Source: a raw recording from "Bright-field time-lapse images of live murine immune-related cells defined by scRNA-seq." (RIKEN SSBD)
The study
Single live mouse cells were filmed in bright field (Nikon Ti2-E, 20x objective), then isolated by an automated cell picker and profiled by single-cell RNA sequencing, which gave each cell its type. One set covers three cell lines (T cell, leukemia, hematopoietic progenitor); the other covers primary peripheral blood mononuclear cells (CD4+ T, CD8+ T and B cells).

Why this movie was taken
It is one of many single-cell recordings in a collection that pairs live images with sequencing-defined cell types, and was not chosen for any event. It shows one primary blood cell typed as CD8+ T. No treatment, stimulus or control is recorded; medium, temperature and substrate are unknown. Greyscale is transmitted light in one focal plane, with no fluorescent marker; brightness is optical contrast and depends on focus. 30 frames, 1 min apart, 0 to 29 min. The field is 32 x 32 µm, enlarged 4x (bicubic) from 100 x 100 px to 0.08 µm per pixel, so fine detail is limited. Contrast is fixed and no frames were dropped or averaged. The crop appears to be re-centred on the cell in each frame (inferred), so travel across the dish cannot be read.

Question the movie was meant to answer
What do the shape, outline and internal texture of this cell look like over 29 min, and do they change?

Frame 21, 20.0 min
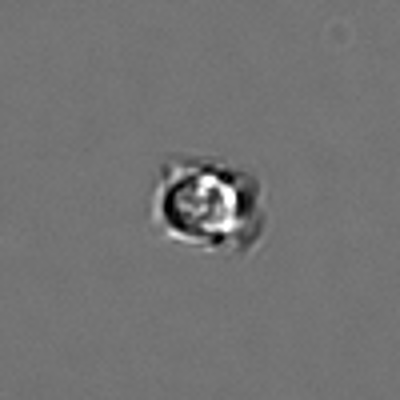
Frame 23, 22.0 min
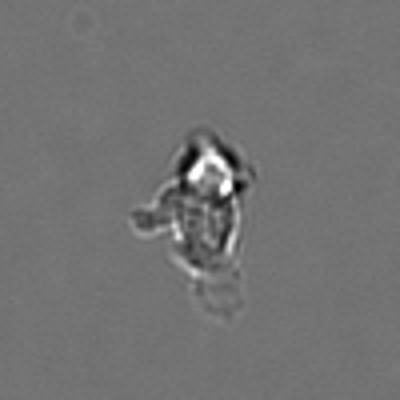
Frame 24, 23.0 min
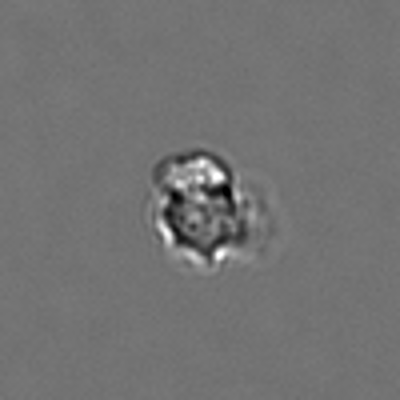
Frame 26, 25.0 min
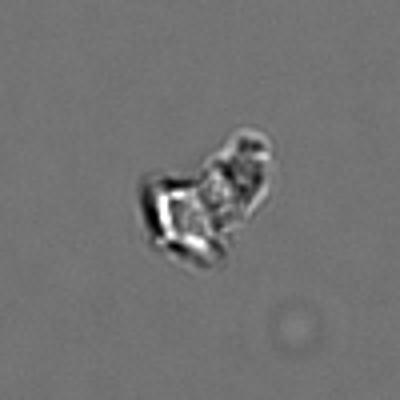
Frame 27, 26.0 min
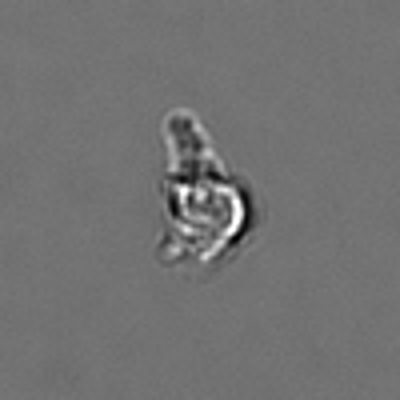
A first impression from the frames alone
A former front may have become the new rear during the near right-angle turn. Seen: at 21 min a ragged flap points forward and opposite a small rear knob. At 22 min the cell has three distinct ends: a finger-like lobe, a strong-contrast cap on the side where the flap had been, and a new pale veil opposite the cap. By 23 min the finger is gone, the cell has moved toward the veil and the cap trails. At 24 min a smooth tip trails on the cap's side. Inference: the cell did not swing its old uropod behind a new front. It may have absorbed that uropod and converted the abandoned front into a rear. The notes stress that polarity survived most turns, so this would be a distinct mode of turning by re-assigning poles.

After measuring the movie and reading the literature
Sharp T cell turn: pole swap unproven
A crawling mouse T cell made a real 90-degree turn in about a minute; in the five other sharp turns measured the old tail appears to swing round, but this one turn fits that rule less well, so whether its former front became its rear cannot be settled from one picture per minute.

The first reader proposed that this CD8+ T cell turned by absorbing its old uropod and converting its former front into a new rear. The turn is real. Whether the poles were re-assigned cannot be told at one frame per minute.

The crop follows the cell, but weak background texture recovers its travel; a debris ring agrees and an immobile cell reads 0.2 um/min. The cell moved 9.4 um up-right between 21 and 22 min and 9.7 um downward between 22 and 23, a 90-degree turn. At 22 min it has a finger on the left, a bright cap on top and a faint veil below, all above noise. It moves toward the veil, the finger disappears, and a tail lies on the cap's side at 24 min.

The knob at 21 min predicts the finger at 22 min to within about 10 degrees, so the finger is probably the uropod. The cap is less certain: it is 32 degrees and 7 um from the former flap, and bright regions occur at either pole. That it is a raised, losing protrusion is my inference.

Did the uropod swing? I modelled a tail dragged behind the measured path. Six turns of at least 70 degrees, in three cells, could be examined. In the other five, swinging fits better than a rear that starts at the old front, 5 of 5. In the reported turn it does not: swing misses by 27 degrees, a front start by 12 and a cap start by 19. This counts against my preferred reading. It is one event, with unblinded hand placement and an assumed error of 15 degrees; any start converges to the side opposite travel, and that simple rule misses by 11. Across all 55 one-minute steps the swing rule barely beats it, 8 against 11 degrees, and it failed by 96 degrees once.

Even so, a 70-degree swing within one minute fits another CD8+ cell, and this cell kept its knob through a similar three-ended shape at 2-3 min. A single missing frame therefore does not show absorption. Sparse sampling and one focal plane could hide a swing.

No source paper was found. The nearest known result is a losing front that retracts and gains myosin in neutrophil-like cells; steering by U-turn versus repolarization is also described.

I favour swing plus retraction of a losing protrusion (about 50%) over re-assignment (about 32%). Imaging every few seconds with a uropod or myosin marker would decide.

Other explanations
Pole re-assignment (uropod absorbed, abandoned front or cap becomes rear): about 32%. For: only turn of 6 where a front start fits better than swing; finger absent at 23; cap and tail at 80, 95, 78 deg. Against: cap not shown to be the flap; bright caps occur at either pole; any start converges toward the side opposite travel after about 15 um, so a good fit is weak evidence; the three candidate starts differ by about one placement error.
Cell lifting or rolling, so ends cannot be matched: about 10%. For: strong out-of-focus contrast in one plane. Against: motion follows the veil and flap, as in crawling.
Flap stuck to the dish and overrun, becoming the finger: about 5%. For: 1.4 um coincidence. Against: old knob predicts the finger too.
Artefact, mixed or other: about 3%. Noise and splicing do not explain the motion or shapes. No frames were averaged or dropped. But the 1-min interval, single focal plane and re-centred 32-um crop could produce the appearance of a pole swap by hiding a swing.

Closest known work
Nearest: PMC10150694 (passages read). HL60 neutrophil-like cells split into competing fronts; one loses and retracts, and myosin light chain accumulates at the losing front after the decision. Same: a former front becoming a retracting end. Differs: forked channels, labelled cells, neutrophil line. Left as new, if real: the same outcome in an unstimulated primary CD8+ T cell with loss of the old uropod.
PMC8595366 (passages read): polarized neutrophils often steer the original front in a U-turn instead of repolarizing; weakly polarized HL60 cells can be reversed by light at the rear. Same: swing versus re-assignment. Differs: 1D channels, optogenetics.
PMC2808253 (passages read): T cells normally have a stable uropod; nocodazole gives transient uropod-like protrusions and frequent turning. Differs: drug-treated.
PMC5614560 (passages read): pseudopod size and number rise when HL60 cells turn. PMC9090490 (passages read): T cells in 3D have a turning motif and surface features static in the lab frame. PMC7265309 (passages read): dendritic cells retract side protrusions. The searches were limited and open-access only.

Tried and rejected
Swing rule as a general proof of swinging: rejected. Over 55 one-minute steps its median error is 8 deg against 20 for no change, but simply placing the tail opposite the step gives 11; step by step it wins only 30 of 55, and 7 of 12 large swings. Only the comparison with a front start at sharp turns separates the ideas.
Failures of the swing rule: other5 at 2-3 min, 96 deg off; this cell at 5-6 min, 40 deg off.
Tail angles were hand-placed, not blind, partly from automatic tips; frames without a clear tail were left out (main 7, 8, 16-20 and 23, and others in other4 and other5). other4 8-9 min was added for the sharp-turn test. other3 and other6 tails were not placed.
Bright cap as a polarity marker and lab-frame overlap as identity: rejected. First lab-frame composite failed, redone.

